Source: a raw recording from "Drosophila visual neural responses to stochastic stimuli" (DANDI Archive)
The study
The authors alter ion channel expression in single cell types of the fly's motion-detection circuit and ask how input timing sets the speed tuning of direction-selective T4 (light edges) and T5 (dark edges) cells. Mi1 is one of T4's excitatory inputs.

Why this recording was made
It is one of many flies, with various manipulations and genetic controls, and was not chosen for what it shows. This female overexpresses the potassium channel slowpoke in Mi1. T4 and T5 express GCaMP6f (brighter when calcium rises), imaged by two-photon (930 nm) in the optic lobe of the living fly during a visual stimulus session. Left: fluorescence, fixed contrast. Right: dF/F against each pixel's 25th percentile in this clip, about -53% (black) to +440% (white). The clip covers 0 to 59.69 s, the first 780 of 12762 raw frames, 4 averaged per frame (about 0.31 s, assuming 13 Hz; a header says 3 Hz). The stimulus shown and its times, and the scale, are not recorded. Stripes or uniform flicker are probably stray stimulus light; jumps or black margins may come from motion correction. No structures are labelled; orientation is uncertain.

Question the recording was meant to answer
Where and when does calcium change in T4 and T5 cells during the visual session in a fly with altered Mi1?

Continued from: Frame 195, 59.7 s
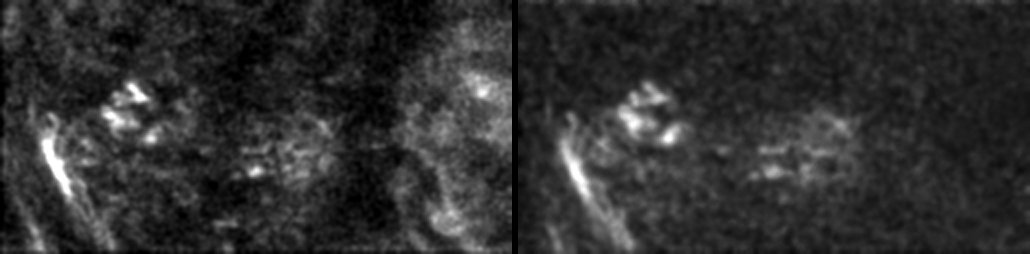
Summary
T4 and T5 cells compare differently timed inputs from neighbouring points in space to compute light- and dark-edge motion respectively. Their axons carry the result to direction-specific lobula plate layers. In this movie their calcium rose in five brief bouts, each a wave passing between neighbouring neurites within about 0.3 s, separated by rest.

A faint local elevation at 0 s was mostly gone within about a second. Activity swept from the lower to the upper margin at 10.8–12.9 s and again, through largely different swellings, at about 23–25 s. The third (33.5–35.7 s) and fourth (45.5 to about 48 s) bouts swept the opposite way, the fourth ending in a fibre bundle at 47.7 s. The fifth entered from the lower margin at 58.8 s and was still advancing at 59.7 s, repeating the first bout's pattern 48.0 s later.

These sweeps fit edges crossing retinotopic columns, with calcium extrusion and GCaMP6f unbinding ending each response. The soma-containing territory, probably lobula plate cortex, changed far less, apart from one rim soma. Focal and alignment shifts altered some details, most clearly from 12.6 to about 20 s.

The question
The movie answers this partly. It shows where and when calcium changes: in fibres, branched neurites and swellings, probably axons and terminals in the lobula plate, in bouts starting near 10.8, 23, 33.5, 45.5 and 58.8 s. Swellings used by bouts one, two and five lie at a different distance from the somata from those used by three and four (compare 12.0, 23.7 and 59.7 s with 34.5 and 46.5 s).

An unmanipulated control fly from the same dataset (Tm3 driver alone) peaks near 12.0, 23.7, 34.5 and 47.1 s and also repeats its pattern after 48.0 s. The rhythm therefore probably belongs to the stimulus, not to slowpoke.

The movie does not show which signals belong to T4 or T5, nor which stimulus drove each bout. Single flies with different cells in focus cannot show whether slowpoke in Mi1 changes response speed or strength.

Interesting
First, four different bouts about 12 s apart precede a repeat at 48.0 s, as if two directions were each shown twice, perhaps once per contrast. Bouts running the same way start about 12 s apart, while a switch of direction shifts the onset because the edge enters from the other side. I am confident of the repeat and the reversal, less so of the contrasts. The stimulus log, or separate T4 and T5 drivers, would test it.

Second, the two directions use different depth strips. Bouts one, two and five use a strip near the fibres and a weaker one near the somata; bouts three and four mainly use a strip between them. Control and sibling flies show a comparable shift in depth. Lobula plate layers run from front-to-back motion, most frontal, through back-to-front and upward to downward, most posterior (PMC5582866), and T4 somata lie in the lobula plate cortex (PMC6797552). The strips are probably such layers. Which layer is which is a guess; a neuropil counterstain and known directions would resolve it.

Third, neurites reach the top of the dF/F range and recover within about a second, while one rim soma about doubles in the third bout (34.8 s) and fades over several seconds. A soma in another fly with the same manipulation does likewise in its third bout. Somatic calcium may follow more weakly and clear more slowly. Confidence is moderate to low, because focus changed too. Tracing single cells and imaging soma and terminal together would test it.

